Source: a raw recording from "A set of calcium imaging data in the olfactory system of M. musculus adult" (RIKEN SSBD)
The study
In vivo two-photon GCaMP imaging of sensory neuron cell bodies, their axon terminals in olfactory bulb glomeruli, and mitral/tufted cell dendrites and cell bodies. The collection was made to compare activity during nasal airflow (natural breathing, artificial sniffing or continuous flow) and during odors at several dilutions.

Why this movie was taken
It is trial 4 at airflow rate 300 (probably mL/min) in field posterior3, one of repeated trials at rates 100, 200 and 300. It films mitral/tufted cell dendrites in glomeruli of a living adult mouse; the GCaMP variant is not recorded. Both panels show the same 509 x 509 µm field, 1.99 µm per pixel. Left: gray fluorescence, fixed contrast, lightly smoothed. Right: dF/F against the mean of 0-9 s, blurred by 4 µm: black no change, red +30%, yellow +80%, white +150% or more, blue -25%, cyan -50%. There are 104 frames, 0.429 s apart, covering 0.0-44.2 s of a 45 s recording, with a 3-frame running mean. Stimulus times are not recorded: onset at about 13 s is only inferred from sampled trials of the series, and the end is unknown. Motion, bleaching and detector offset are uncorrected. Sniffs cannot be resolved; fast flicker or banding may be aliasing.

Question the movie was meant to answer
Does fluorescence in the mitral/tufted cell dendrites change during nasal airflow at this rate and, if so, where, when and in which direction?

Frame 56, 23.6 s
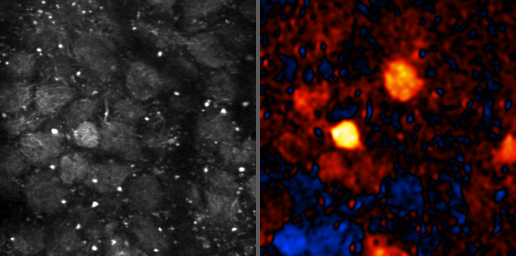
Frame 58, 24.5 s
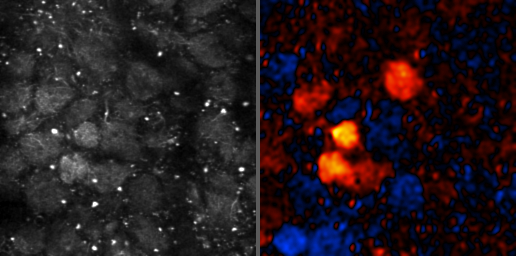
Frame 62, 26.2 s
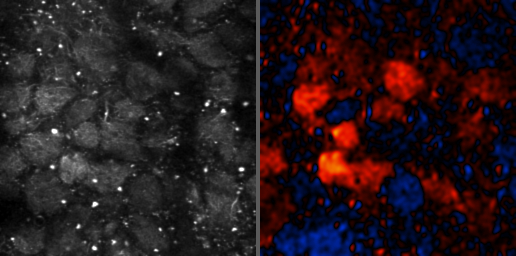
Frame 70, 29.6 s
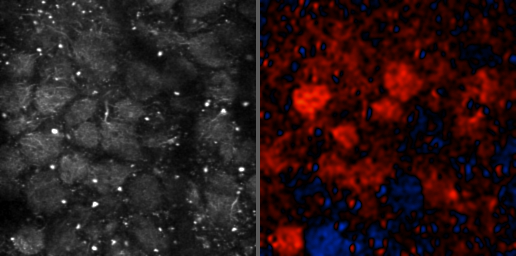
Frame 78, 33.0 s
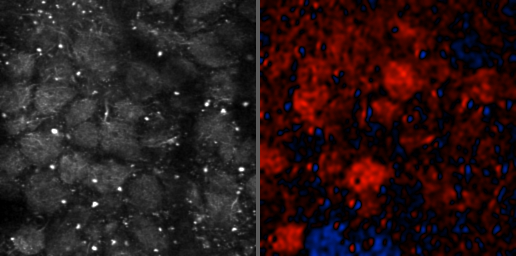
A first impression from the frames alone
A glomerulus weakly driven during airflow responds strongly as airflow probably ends. Seen: this tuft is near rest late in airflow, rises to about 20% at 23.6 s, 54% at 24.5 s and 57% near 24.9 s, just as widely separated strong tufts collapse together, and its raw fluorescence brightens too. The notes record the same rise in every companion trial checked, including one at rate 100 in which the strong tufts had faded seconds earlier. Established: some juxtaglomerular neurons respond to odor offset. Inference: its tufts may signal the end of flow, through rebound, sensory axons sensitive to flow decrease, or a pressure transient at valve closure. Release from the strong neighbors' inhibition fits the rate-100 trial less well.

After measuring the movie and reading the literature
One glomerulus lights up when airflow apparently stops
In one field of a mouse's olfactory bulb, one glomerulus that barely responds while air apparently flows through the nose brightened in all six trials examined, about 10 seconds after the flow seems to begin and as the most strongly driven glomeruli faded, though no record of when the air was switched off is available.

In the olfactory bulb, axons of each receptor type meet in a glomerulus, where mitral and tufted cells read them out. Nasal airflow alone can drive many glomeruli. Here most brighten near 13.5 s, when flow apparently starts, and a few stay bright for about 10 s.

The limits come first. No valve, pressure or breathing trace exists, flow duration was never varied, and there is one field from probably one mouse. That 24 s is the end of flow is inferred.

The event itself is firmly seen. One glomerulus, about 60 um across, goes from +6% to +68% between frames 53 and 59, half-rising at 23.9 s. Its outline came from the other five movies. It repeats in 6 of 6 trials, always half-rising at 23.9-24.2 s and peaking at 45-75%. The same step measured elsewhere never exceeds 0.074 before flow or 0.23 around onset; the event is 0.38-0.68. With neuropil subtracted, the event remains (0.38-0.57) and the onset response nearly disappears (0.02-0.12). At rates 200-300 the brightest tufts lose their sustained signal within about half a second of it. Bright puncta are steady, drift is below a pixel, and the rise fills the tuft while its bright neighbour falls. The running mean can smear timing by about 0.4 s but cannot create a multi-second rise confined to one tuft.

The adjoining glomerulus is not part of this: in 6 of 6 trials it responds more at onset. Only 1 of 256 tiles exceeds +0.3 in every movie, inside the tuft; a weaker patch lies at the left edge.

The mechanism is untested. Release from the bright neighbours should grow with their fall, and it does not: the leading tuft falls about three times more at rate 300 than at rate 100, without a larger OFF step. The apparent opposite trend weakens after neuropil subtraction and rests on six trials. I slightly favour rebound within its own circuit, but the tuft stays at baseline during flow, so no clear suppression precedes the rise. At rate 100 the whole field also rises slightly, which would suit a change in breathing or a pressure transient. Sensory axons tuned to falling flow, and stray odor, also remain open.

OFF responses are known: with odors, 2% of 91 responding glomerular regions were OFF, and varying odor duration confirmed offset coding in cells (PMC3578271). What is left as new is one mitral/tufted tuft doing this with apparent airflow alone, at three rates. The probable source paper could not be opened and may plot this trace. Varied flow duration, nasal pressure and axon imaging would decide.

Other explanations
Probabilities are approximate, sum with the 0.35 above to 1.
1. Sensory axons responding to falling flow or reversed pressure (0.2): fits timing and specificity; untested.
2. Valve transient or change of sniffing at offset (0.2): inseparable without traces. Awake mice sniff more at odor offset (PMC3610170). Strong tufts fall rather than rise, against a generic drive; but at rate 100 the annulus rises +0.15 and the whole field to about +0.09, compatible with it.
3. Odor impurity or odor entering as flow stops (0.1): not excluded.
4. Release from the bright neighbours' inhibition in proportion to their activity (0.1): lead falls about 1.5 at rate 300 and 0.4-0.5 at rate 100, yet A's step is not larger at 300 (0.38-0.57 raw, against 0.62-0.68). Neuropil subtraction weakens the opposite trend (r with lead drop -0.58, n=6, not significant; 0.38-0.54 against 0.52-0.57), so the data show only no positive scaling. Saturating or unseen inhibition remains possible.
5. Late response or fixed-clock event unrelated to flow end (0.05): duration was never varied; coincidence with collapse of sustained tufts at 200-300 is against it. At rate 100 that collapse is too small and noisy to time (half-falls 23.6-24.7 s).
Rejected: free-running breath or spontaneous event (6/6 timing); motion, focus, saturation, display, halo.

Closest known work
NEAREST, PMC3578271 (opened): two-photon imaging of mouse bulb with synthetic dye. Of 91 responding glomerular regions 2% were OFF to odor, as were 3% of 1073 responding cells; for OFF cells, varying odor duration showed they follow the offset; 4 of 7 inhibited neurons rebounded. Same: a rare glomerular calcium rise at stimulus offset. Differs: odor rather than plain flow, mixed-cell dye rather than M/T tufts, and they varied duration. Left as new: one M/T tuft with this response to apparent airflow offset, at three flow rates.
PMC6397952 (opened at passages): some M/T cells prefer concentration decrements. Differs: odor, single units.
PMC8127944 (opened at passages): M/T glomeruli in odor plumes; cites rebound excitation of tufted cells after inhibition.
PMC13116878 (opened at passages): glomerulus-specific basal activity depends on nasal airflow; no offset response in passages read.
PMC3027679 (opened at passages): nasal flow alone modulates rat M/T activity; no match for 'offset' or 'rebound'.
PMC3610170 (opened at passages): sniff bursts at odor offset can cause apparent responses.
PMC11908152 (opened): none of the offset terms matched.
PMC7335155 (opened at passages): OSN mixture antagonism; not about airflow offset.

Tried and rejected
Drift, focus, saturation, halo and baseline fluctuation do not explain the event. My own idea that a dip below baseline at rate 100 supports rebound was dropped: rate 200 dips too, and neuropil-subtracted dips are similar at all rates and near noise. My idea that the OFF step is larger at lower rate was weakened: neuropil subtraction reduces r from -0.80 to -0.64, n=6. 'Both adjoining glomeruli are OFF' fails: B is larger at onset in 6 of 6. A broad strong OFF population fails: 1 of 256 tiles exceeds +0.3 in all movies. Ten literature searches gave no airflow-offset glomerulus.

